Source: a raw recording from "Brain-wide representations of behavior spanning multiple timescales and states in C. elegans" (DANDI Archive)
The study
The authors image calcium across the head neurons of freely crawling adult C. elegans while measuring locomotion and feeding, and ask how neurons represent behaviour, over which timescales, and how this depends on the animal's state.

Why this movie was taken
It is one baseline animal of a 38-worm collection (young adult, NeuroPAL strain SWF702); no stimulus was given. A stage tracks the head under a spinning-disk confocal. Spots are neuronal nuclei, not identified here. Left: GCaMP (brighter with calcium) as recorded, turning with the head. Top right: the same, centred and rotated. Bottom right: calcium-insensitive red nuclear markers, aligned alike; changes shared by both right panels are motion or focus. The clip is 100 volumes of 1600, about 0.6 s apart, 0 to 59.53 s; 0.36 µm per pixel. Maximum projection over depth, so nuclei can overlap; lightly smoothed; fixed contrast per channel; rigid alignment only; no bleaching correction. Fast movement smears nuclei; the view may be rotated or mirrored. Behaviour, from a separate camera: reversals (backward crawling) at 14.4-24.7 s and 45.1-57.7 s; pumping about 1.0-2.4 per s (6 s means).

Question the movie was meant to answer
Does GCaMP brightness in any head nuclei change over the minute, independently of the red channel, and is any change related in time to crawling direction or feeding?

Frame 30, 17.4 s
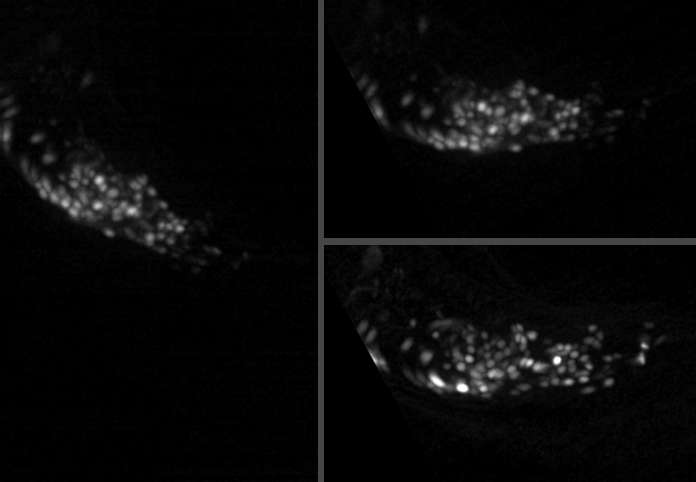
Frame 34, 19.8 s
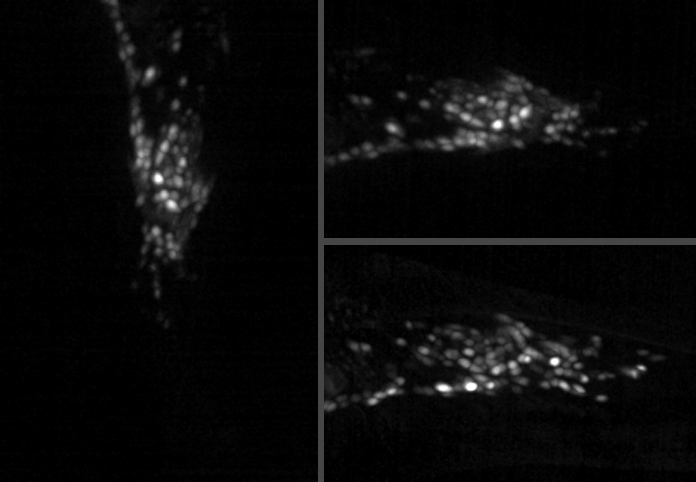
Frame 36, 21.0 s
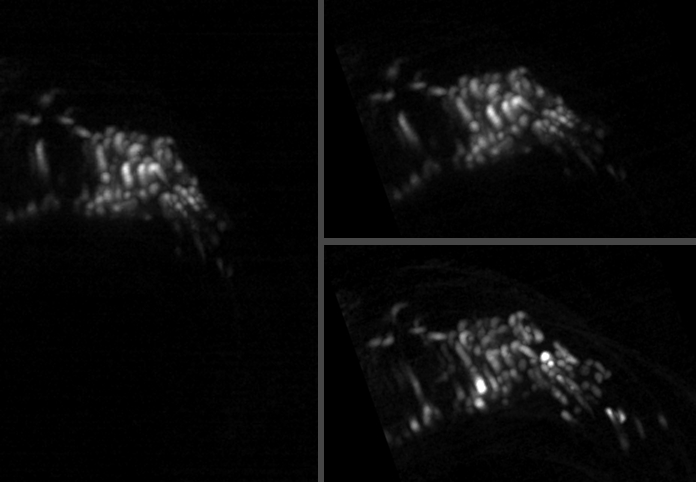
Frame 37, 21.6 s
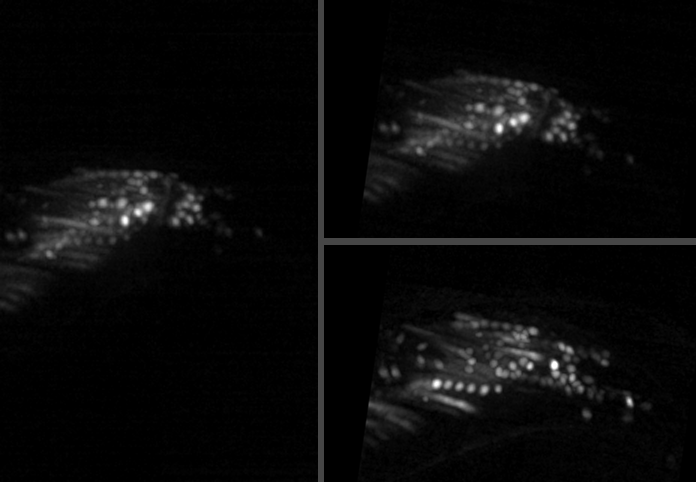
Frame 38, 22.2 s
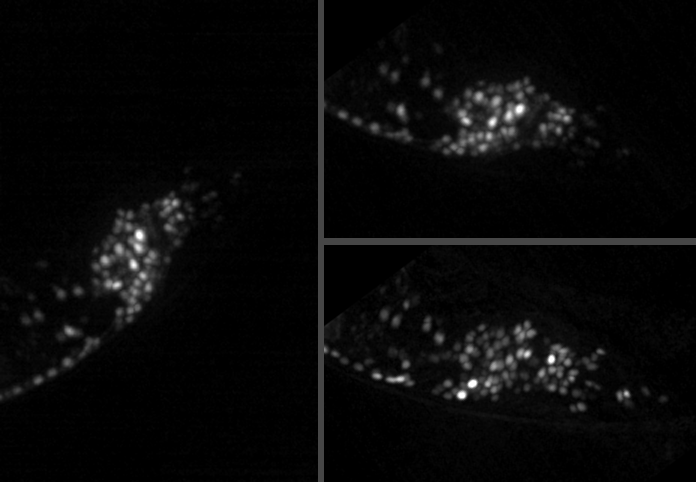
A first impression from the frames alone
Reversal-linked neurons rise seconds after backward crawling starts, with a different delay each time. Seen: the cells stand out at about 18.0 s in the first reversal (onset 14.4 s) and clearly climb only at 49.9-50.5 s in the second (onset 45.1 s), without a matching red rise. The order relative to posture also flips: the first rise precedes the probable ventral bend at 21.0 s, while the second follows the one at 48.1 s, so the signal is not simply locked to that bend. Known: AVA and AVE usually rise close to reversal onset. Inference: delays of about 3.5 and 5 s seem long for GCaMP kinetics alone, so these cells may integrate reversal duration, join a later phase or prepare the turn. The earlier AVA/AVE suggestion may be wrong, or an early rise may have been hidden by overlap.

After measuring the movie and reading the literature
Reversal neurons ramp up; changing delay not shown
Two head neurons brighten over several seconds in both of this worm's backward crawls, but the idea that they start after a long delay that changes each time depends on how brightness is measured and is not established.

The deciding test, identified neurons in 3D over all reversals, cannot be run on this clip: it is a depth projection with two reversals. A start within 1 s in both reversals was not shown either.

When a worm backs up, some interneurons behind the nerve ring become active. The first reader saw such cells stand out about 3.5 s into one reversal and 5 s into the next, and proposed a delay that changes each time.

The brightening is real. The cell nearest the ring (A) and the middle cell (B) rose in 2 of 2 reversals, B's GCaMP about doubling, while red showed no matching rise over the reversal and the ganglion median stayed flat. A pair bright in forward crawling fell at the same time.

The changing delay depends on the measure. Half-rise comes later in the second reversal in 1 of 4 traces (B, GCaMP alone, 3.5 vs 4.9 s) and earlier in 3 of 4 (B ratio 3.7 vs 3.3; A GCaMP 4.8 vs 4.1; A ratio 4.6 vs 3.3 s). Against my reading, the first frame above baseline noise is later in the second reversal in 3 of 4 trace pairs (B ratio 1.2 vs 2.4; A ratio 3.0 vs 4.2; A GCaMP 3.6 vs 4.8 s), and A's ratio is noisy even in forward crawling. The differences exceed placement error but disagree in sign, so neither a changing delay nor an equal one is established.

B's abrupt steps, which caught the eye, are partly shared with red: from 48.7 to 51.1 s red rises 46% and GCaMP 66%. Movement, depth or overlap in the projection can therefore shape the fine timing, though not the whole rise. Display saturation also clips the plateaus. A crude bend measure follows GCaMP inversely in the second reversal (r = -0.82 for B) but not the first (-0.22), so bend locking is unproved.

In three of five other movies, near-ring cells chosen because they brighten showed multi-second rises in 5 of 6 reversals, starting within 1.4 s of onset in 5 of 6 by GCaMP and 4 of 6 by ratio. They may not be the same cells.

This resembles print. The nearest paper opened, PMC8439659, describes AVA rising from reversal onset, peaking near its end and decaying slowly; PMC7338056 measures AIB's ramp trial by trial. Nothing new is established beyond them. The source paper could not be read.

My conclusion, at about 0.7, is that a known kind of reversal ramp becomes visible late. Identity, integration and turn preparation are untested.

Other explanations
1. The delay truly changes, longer in reversal 2.
FOR: B GCaMP 50% +1.4 s; 3 SD times later in 3 of 4 trace pairs. AGAINST: 50% times earlier in 3 of 4; B's late climb coincides with a 46% red rise; n = 2. About 0.12.

2. Rise speed differs, faster in reversal 2.
FOR: B ratio ramp 5.8 vs 3.0 s, non-overlapping midpoints, A 50% earlier. AGAINST: B GCaMP; saturation; A ratio noisy in forward crawling. About 0.2, cannot tell; can coexist with the best explanation.

3. Integration of reversal duration or turn preparation.
FOR: ramp shape; published AIB ramps steeper before turns (PMC7338056). AGAINST: no test possible with two reversals of 10.3 and 12.6 s. Untested, about 0.2 as contributor.

4. Locked to head bend.
FOR: r = -0.82 in reversal 2. AGAINST: -0.22 in reversal 1 and -0.27 overall (B GCaMP); a trend can create r within one reversal. About 0.1 for the whole rise; more likely for the fine steps.

5. Indicator lag alone.
FOR: slow onset. AGAINST: a 3 s time constant gives 50% at 2.1 s, observed 3.3-4.9 s. About 0.1 as sole cause; the indicator's true constant was not measured.

6. Motion, focus, bleaching or mistracking for the rise itself.
AGAINST: whole-reversal red and ganglion median do not rise; a forward-bright pair falls. About 0.04.

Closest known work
NEAREST: PMC8439659 (opened, passages). SAME: freely moving population imaging; AVA transients begin at backward onset, peak around its end, then decay slowly; some neurons peak only in some reversals. DIFFERS: AVA identified; no per-reversal delay in the passages read. Left as new: nothing established; a delay that changes between reversals would be the only addition and is unsupported.

PMC7338056 (opened, passages). SAME: AIB calcium ramps in reversals, slope per trial; AVA, AVE, AIB and RIM rise in backward movement. DIFFERS: identified cells, slope not delay, steeper before omega turns.

PMC13246447 (opened, passages; overlapping authors). SAME: RIM aligned to 738 reversal starts, split by length and speed; SAAV ramps. DIFFERS: odour navigation, many animals.

PMC8570696 (opened, passages). SAME: AIB, AVA, RIM active in reversals. DIFFERS: mainly behaviour and manipulation.

PMC7014571 (opened, passages). SAME: slow forward/reverse command signal. DIFFERS: nested faster oscillations.

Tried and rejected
Pixel maps in other movies: too posture-blurred to time. B ratio at several frames between 38 and 44 s: disc jumped to a red-poor neighbour, excluded. B GCaMP hinge in reversal 2 (-1.6 s): driven by the step at 0.6 s and a long fitted ramp, not used as an early start. 386 cell V (one misplaced frame, short baseline; ratio breaks 5.5 and -0.2 s) and 388 cell Y (weak red; GCaMP break 0.5 s, ratio -2.2 s): not counted. Earlier statement that the delay difference lies within measurement error: withdrawn, because a check shows differences larger than placement jitter but opposite in sign between measures. Best-shift values also change sign with disc size for A (-1.2 to +0.9 s). Cell identification, and correlation with speed or pumping (only 3 s and 6 s means), were not attempted.

